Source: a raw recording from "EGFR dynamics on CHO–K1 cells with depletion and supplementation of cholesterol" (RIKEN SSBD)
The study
The authors record single-molecule TIRF clips of the receptor EGFR in the basal membrane of living CHO-K1 (Chinese hamster ovary) cells, to examine how membrane cholesterol affects its lateral diffusion and clustering. Control and cholesterol-depleted cells (methyl-beta-cyclodextrin, MbCD) are filmed with and without EGF; add-back cells with EGF only. Each movie is a different field, not a before-and-after pair.

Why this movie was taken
It is the add-back condition. Cells were depleted with MbCD, then given cholesterol, and stimulated with EGF. Doses and durations are unknown; EGF is inferred to have been added before the clip. Greyscale is EGFR-GFP in the membrane facing the glass. A spot on a cell can be one receptor or several unresolved ones; spots outside cells may be background particles. Single panel, 55 µm across (0.072 µm per pixel), 30 frames at 30 per second, about 1 s; scale and rate are as listed by the archive, not confirmed by the file. Each frame is spatially smoothed, with no time averaging or bleaching correction. Contrast is fixed within this movie, so brightness cannot be compared between movies. Fine grain and faint lines are inferred to be camera noise.

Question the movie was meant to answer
How does EGFR move and cluster in the membrane of EGF-stimulated cells after cholesterol is restored?

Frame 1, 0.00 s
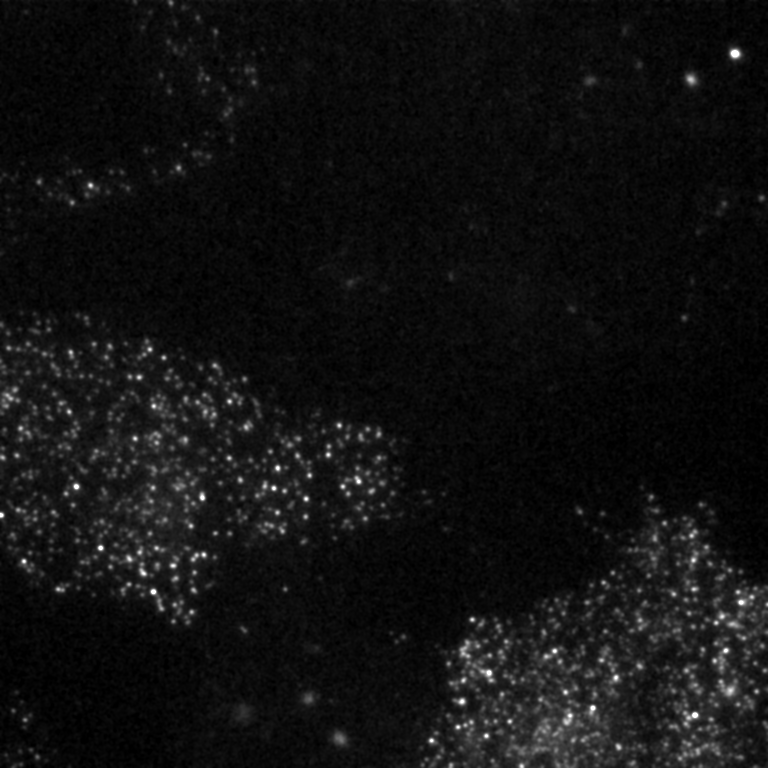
These CHO-K1 cells display EGFR-GFP in the plasma membrane pressed against the glass, where TIRF excites only the lowest hundred or so nanometres. CHO cells are known to make little or no EGFR of their own, so the tagged receptor should be nearly the whole population. In other work, EGF binding favours receptor dimers and larger assemblies, the kinase domains phosphorylate partner tails, adaptors dock, and liganded receptors slow down and enter clathrin-coated pits. Cholesterol affects lipid packing and membrane organisation, so removing and restoring it may alter both receptor mobility and encounters between receptors. This clip probes the restored, EGF-stimulated state.

Two cells carry receptors across their whole visible footprint, out to the margins and short protrusions, as hundreds of separate spots rather than a few large patches. A third cell shows receptors mainly in a band along its edge, probably because its central membrane sits farther from the glass. Spot brightness varies widely: the brightest probably hold several receptors, though chance overlap or membrane height could contribute. The haze beneath the cell centres may be unresolved or deeper receptor. One frame cannot reveal mobility, nor whether EGF or cholesterol produced this pattern.

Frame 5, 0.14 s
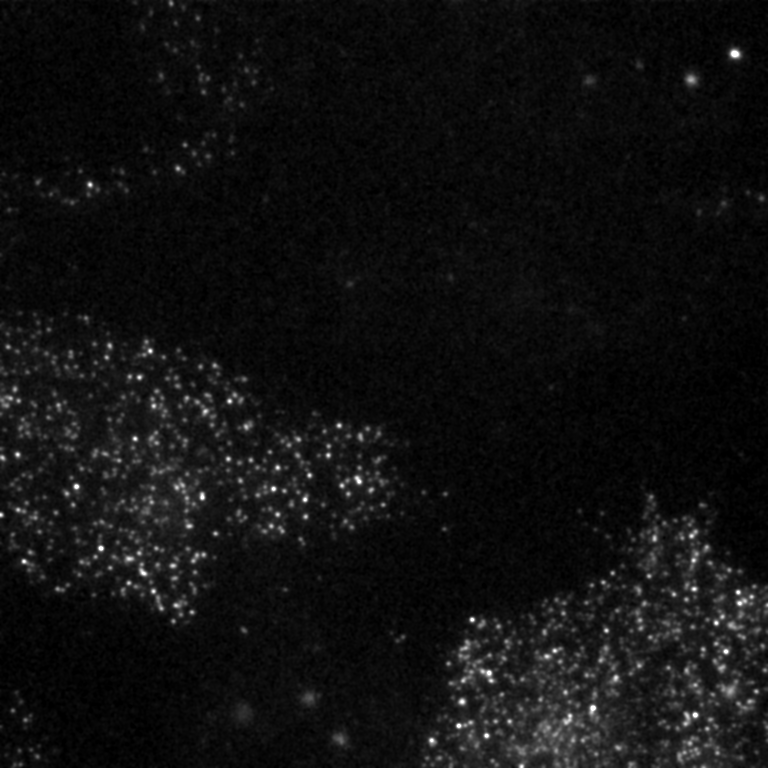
Many EGFRs barely move over these 0.14 s, while others probably diffuse among them. Several of the brightest assemblies in the left-hand cell, including those beside its central haze, hold position to within a few tens of nanometres. That fits receptors slowed by clustering, cytoskeletal confinement or capture in coated pits, all of which are known for EGF-bound EGFR, though this clip cannot say which applies. Dimmer spots between them shift, fade and appear from frame to frame. Some of these are probably monomers or small oligomers diffusing, but blinking, bleaching and spot overlap could look the same.

One bright assembly near this cell's lower margin loses about a third of its signal between 0.03 and 0.07 s, leaving a weaker spot in place. It probably held more than one GFP, some of which bleached or entered a dark state; a receptor leaving is possible, but none is seen departing. Cell outlines are unchanged, so the movement is within the membrane. No clear, lasting cluster merger occurs.

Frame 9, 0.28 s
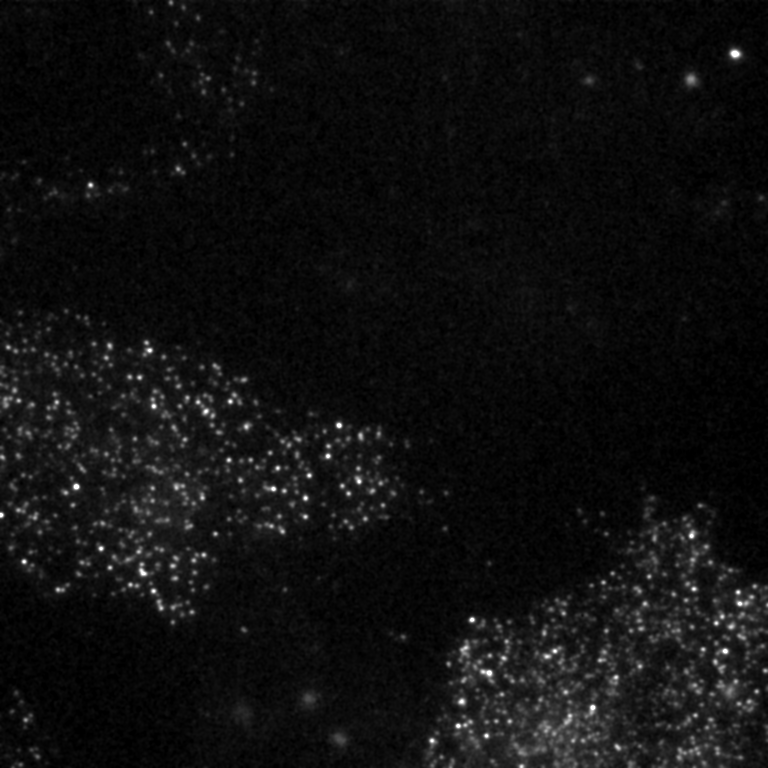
Many EGFR assemblies stay confined while others lose signal, and no lasting merger is evident. In the left-hand cell, the bright assembly left of the central haze and two neighbours about 0.7 µm apart nearer the upper margin keep their places and remain separate. In CHO-K1 cells, EGFR-GFP diffuses on average at about 0.16 µm²/s at rest and 0.065 µm²/s after EGF (PMC6076334), which would typically carry it 0.2-0.3 µm in this interval, so these stationary receptors are slower or held by clustering, the cortex or coated pits. Not all are held: up and to the right of the haze, two dim overlapping receptors come apart from 0.21 s and lie about 0.6 µm apart by 0.28 s.

Two other assemblies, one at the right edge of the haze and one above it, stay in place through 0.24 s and then dim sharply by 0.28 s. Loss in place over about one frame fits GFP bleaching or blinking better than gradual diffusion away. Endocytosis is a less likely explanation, because coated pits last about a minute (PMC2731173). Such losses thin the visible receptors without proving that clusters have come apart.

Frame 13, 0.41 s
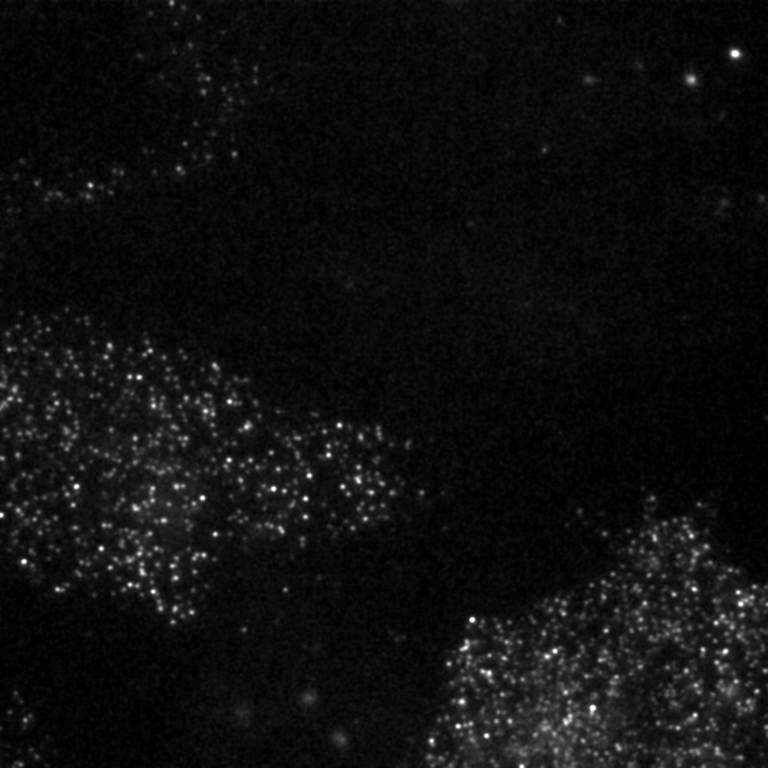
The EGFR population remains largely confined, and two sites show that a lost signal need not mean a lost receptor. At the right edge of the left-hand cell's haze, the assembly that dimmed by 0.28 s is bright again by 0.31 s and holds position through 0.41 s. The one above the haze also returns, but only briefly, at 0.38 s, before dimming again by 0.41 s. Reversible GFP blinking now fits these sites better than permanent bleaching. A second receptor arriving at the same trap is possible, though no approaching spot can be followed.

The assembly left of the haze and the close pair near the upper margin still hold their places, and the pair remains separate. A bright, elongated assembly near the lower margin weakens around 0.38 s but leaves signal in place, as expected if some of several GFPs went dark. Dimmer receptors keep rearranging, and only a few isolated ones can be followed reliably. Thus fluctuating brightness here does not by itself show clusters assembling or dispersing.

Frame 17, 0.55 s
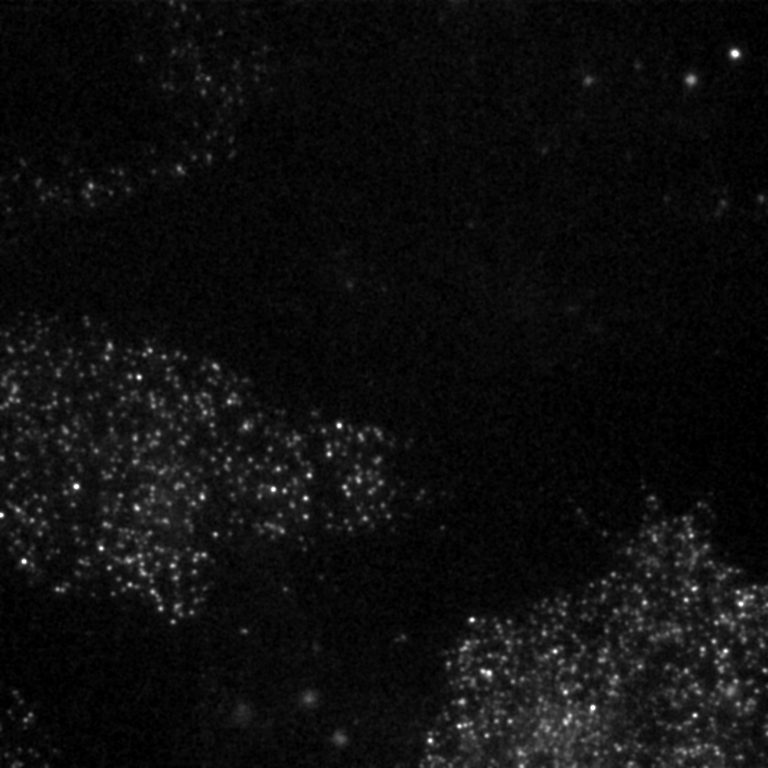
The visible EGFR population is being thinned by loss of GFP signal while the surviving assemblies stay confined. The left-hand cell's total signal has fallen steadily from the start, by nearly a fifth at 0.55 s, as bleaching would do. Its brighter spots, and those of the right-hand cell, also dim together after 0.45 s with no matching gain in neighbouring assemblies, which is hard to explain by receptors gathering into clusters. Fainter particles off the cells do not dim in step, arguing against falling illumination, though a slight focus shift could contribute to a loss shared by separate cells.

In the close pair near the upper margin, the left member loses nearly half its signal between 0.45 and 0.52 s, while the right one neither moves nor brightens, so the pair has not merged. Another assembly, up and to the right of the haze, drops sharply between 0.41 and 0.45 s and does not recover by 0.55 s.

The assembly left of the haze remains bright and fixed, now for over half a second. By contrast, one dim receptor up and to the right of the haze moves almost 0.5 µm between 0.41 and 0.55 s, so confinement is not universal. Whether restored cholesterol contributes cannot be judged from this clip alone.

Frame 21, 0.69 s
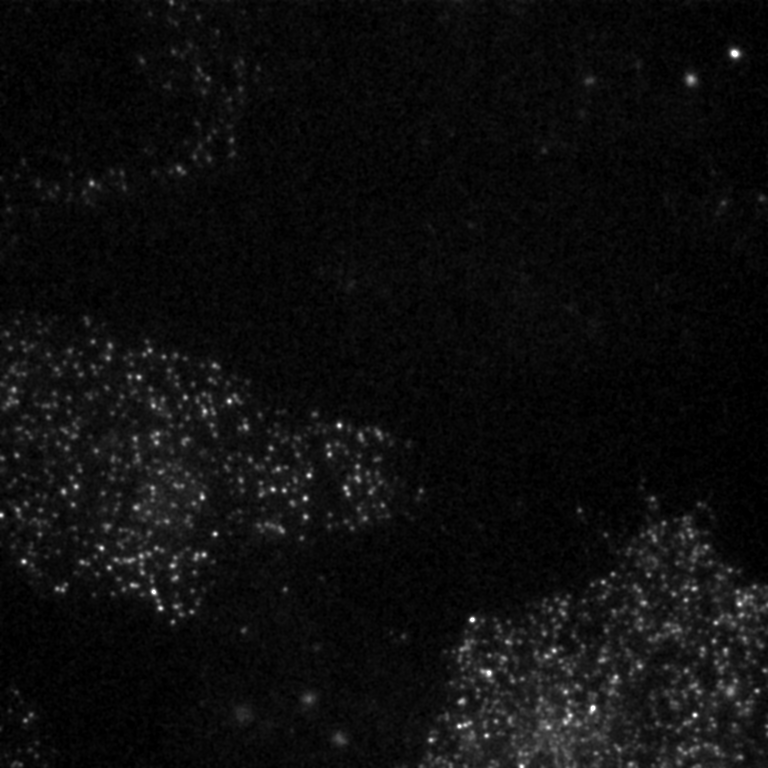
The immobile EGFR assemblies are still losing GFP signal where they sit, while a few sites brighten. The assembly left of the left-hand cell's haze, bright and fixed until 0.62 s, weakens by 0.66 s and again by 0.69 s without leaving its place; it had been at the display's brightness limit, so earlier partial losses may be hidden. This fits several GFPs in one confined cluster bleaching or blinking off in succession, though receptors could also have left unseen. Another bright assembly, to the right of the haze, loses about half its signal between 0.55 and 0.59 s and stays weaker.

An assembly near the upper-right margin of this cell, dim at 0.55 s, brightens by 0.62-0.66 s and keeps that gain at 0.69 s. It was at least as bright at 0.48 s, so this is a recovery in place, which GFP blinking explains more simply than a receptor joining. The close pair near the upper margin remains separate. The dim mobile receptor up and to the right of the haze keeps moving until 0.62 s, about 0.9 µm in all since 0.07 s, then is lost from view. Most bright assemblies remain confined, with cluster growth unproven.

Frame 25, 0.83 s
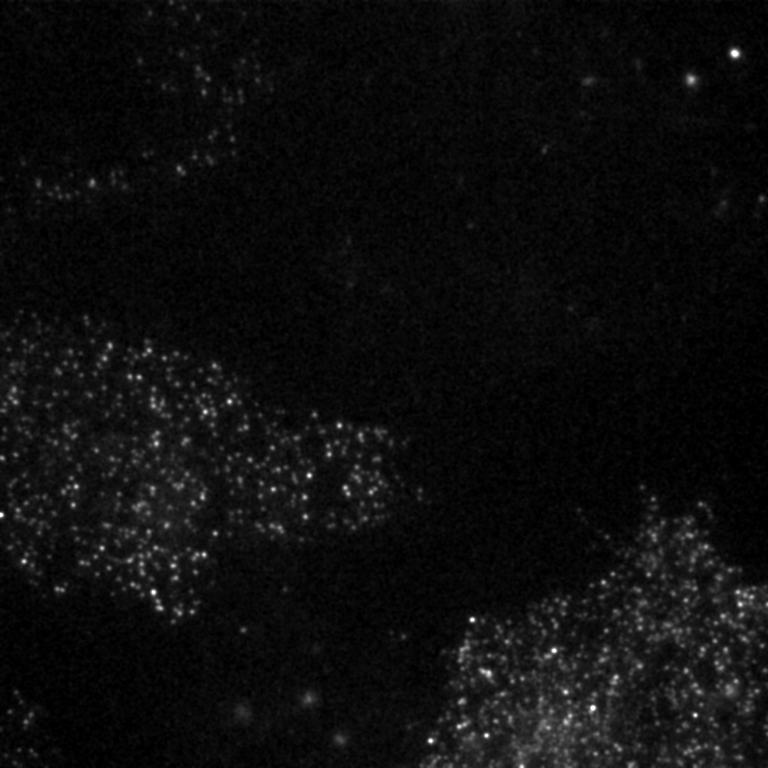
EGFR assemblies in the left-hand cell remain confined while their GFP signal turns off and on in place. A bright assembly near the lower margin, below and to the right of the haze, loses about a third of its signal between 0.69 and 0.72 s and stays reduced at the same position through 0.83 s. That abrupt, partial loss fits bleaching or a longer dark state in a site holding several GFPs, though a receptor leaving unseen remains possible. The long-fixed assembly left of the haze dims further at 0.76 s and then partly recovers by 0.79 s without moving.

In the close pair near the upper margin, the left member fades at 0.72 s and returns by 0.79 s at its old position, while the right one dims by 0.83 s. Such recovery favours GFP blinking at a retained receptor, and the two still have not merged. In the right-hand cell, a site above the haze that weakened at 0.69-0.72 s is back to its original brightness by 0.79-0.83 s. Because this only restores what was there, it is not evidence of clustering.

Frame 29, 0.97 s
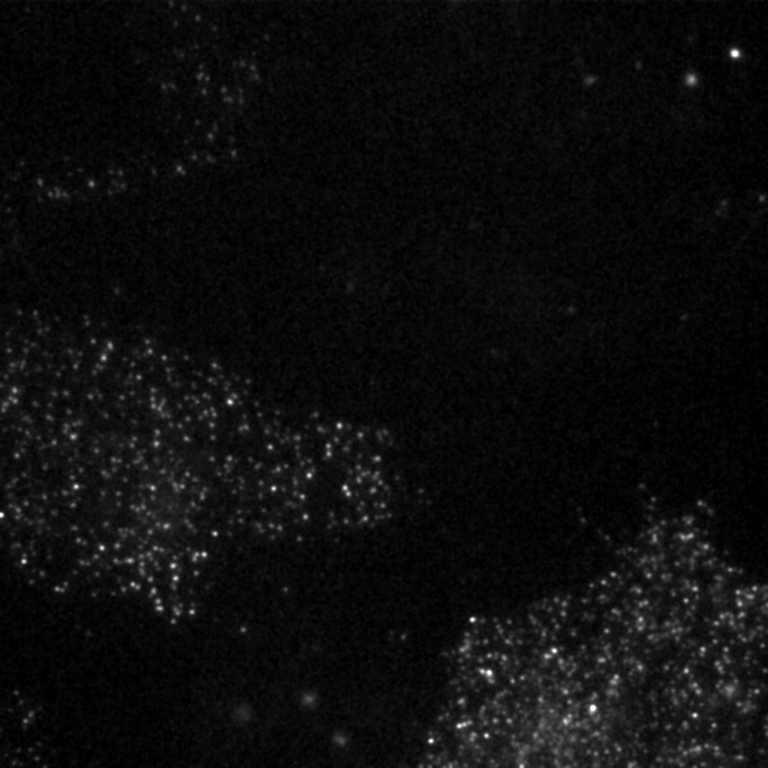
EGFR in the left-hand cell ends the clip much as before: many assemblies stay confined while their GFP signal rises and falls in place. The assembly that stood out near the cell's lower tip loses about a third of its signal between 0.83 and 0.86 s and weakens further by 0.97 s, still in position. It had already faded near 0.59 s and returned by 0.69 s, so blinking among several GFPs fits at least as well as bleaching. In the close pair, the left member fades by 0.90 s and the right by 0.93 s, so the pair dims without merging.

Near the upper-right margin, one assembly dims at 0.86 s as a spot about 0.7 µm away brightens. This looks like a jump, but free diffusion would typically carry a receptor only 0.1-0.2 µm in one frame, and both sites are visible before and after, so they are two independently fluctuating sites. A neighbouring bright assembly keeps its place throughout.

Over this second, about half of the receptor spots that can be tracked move less than 0.1 µm in 0.17 s, far less than free EGFR would, so confinement is well supported but cluster growth is not; cholesterol's role requires comparing tracks across the control, depleted and restored conditions.

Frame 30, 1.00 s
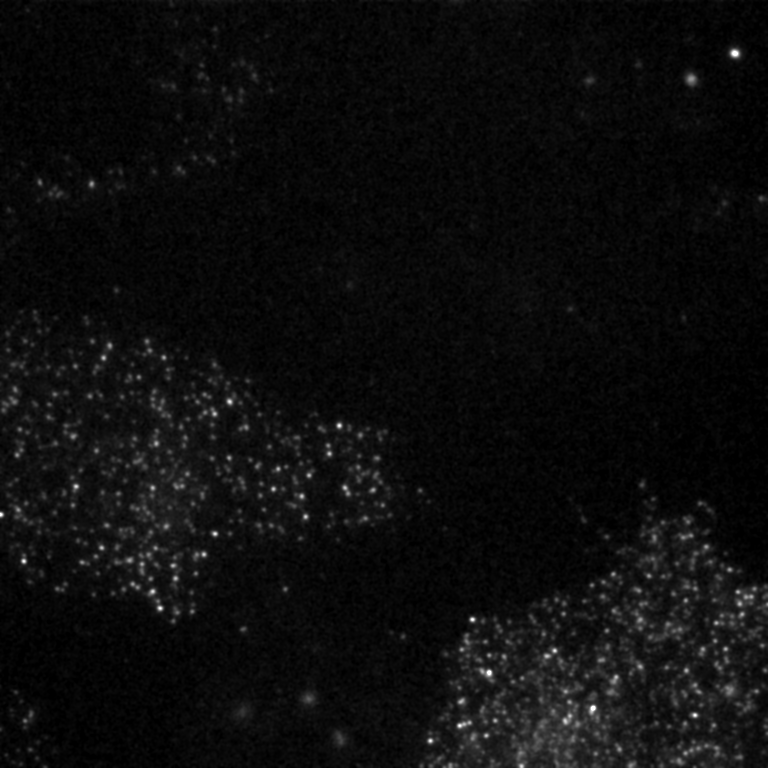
The EGFR pattern hardly changes in this last frame: most assemblies in the left-hand cell stay within about 0.1 µm while their GFP signal goes up or down in place. Such a short interval adds little new evidence for confinement, since even a freely diffusing receptor would typically move only 0.1-0.2 µm.

Near this cell's lower tip, two dimmed sites brighten by about half without moving, while a third at the tip's right edge dims. Toward the cell's right end, one spot loses half its signal as another about 1.6 µm away brightens, too far for a receptor to have crossed in one frame. Gains and losses at fixed sites within one frame probably reflect mainly GFP blinking, although unseen receptor exchange could contribute. The bright assembly near the upper-right margin holds its place while a neighbour about 1.4 µm away brightens, and the two stay separate.

These recoveries show that not every late loss is permanent bleaching. They do not show clusters growing or what the restored cholesterol contributes.

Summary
EGF-bound EGFR normally dimerises, phosphorylates its partner's tail and recruits adaptors. In other work it then slows and enters larger assemblies or coated pits. These CHO-K1 cells, with cholesterol restored, display EGFR-GFP as hundreds of separate spots across two cell footprints and along the edge of a third (0.00 s). Many brighter assemblies keep their places: one near the left-hand cell's upper-right margin and one above the haze in the right-hand cell are still there at 1.00 s. Most dimmer receptors rearrange too densely to follow, but a few isolated ones can be: one travels about 0.9 µm between 0.07 and 0.62 s.

The main change is loss of GFP signal, steady from the start in all three cells; by 1.00 s the left-hand cell has lost about a third and the right-hand cell about a fifth. Many losses are abrupt and in place, as at 0.28, 0.59, 0.72 and 0.86 s, and roughly half of the abrupt ones later recover, as at 0.31, 0.79 and 1.00 s. Bleaching and blinking explain this better than clusters dispersing. The cell outlines barely change, and no endocytosis or lasting merger is seen.

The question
The movie answers this partly. In these EGF-stimulated, cholesterol-restored cells, about half of the trackable EGFR spots move less than 0.1 µm in 0.17 s, and the brightest stay within a few tens of nanometres for up to a second; 0.00, 0.28, 0.55, 0.83 and 1.00 s show this best. Bright, fixed spots are the easiest to follow, so the mobile fraction is probably underestimated and no reliable diffusion coefficient is given.

Clustering is less clear. Uneven brightness and stepwise dimming (0.66-0.72 s) suggest that some spots hold several receptors, but no cluster visibly grows, and the close pair stays separate. This movie alone cannot assign confinement to EGF or cholesterol. In the companion clips, about half of the spots are similarly confined in the EGF-stimulated control and cholesterol-depleted cells, but only about a fifth in the unstimulated control. That points to EGF more than cholesterol, but with one field per condition it needs replicates, and spot intensities must be compared on a common scale.

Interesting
1. EGFR is sparse in a patch 1-2 µm wide just inside the left-hand cell's right end, at 0.00 s and still at 1.00 s. The membrane may be lifted there, or the cortex or an adhesion may exclude receptors. The patch is clear, its cause is not, and one second is too short for free diffusion to fill it. A uniform membrane dye with interference-reflection and paxillin imaging would separate these.

2. Some sites regain signal where they lost it (0.31, 0.79 s). Blinking is likelier, but a lasting trap such as a coated pit could capture successive receptors. I am confident of the recoveries, less of the cause. Imaging clathrin alongside EGFR carrying a photostable dye would test this.

3. The third cell keeps visible EGFR mainly along its edge. Loose central attachment is likelier than receptor sorting to the margin, but this is a guess. A membrane dye viewed in TIRF and at greater depth would show which, and control fields whether cholesterol treatment matters.

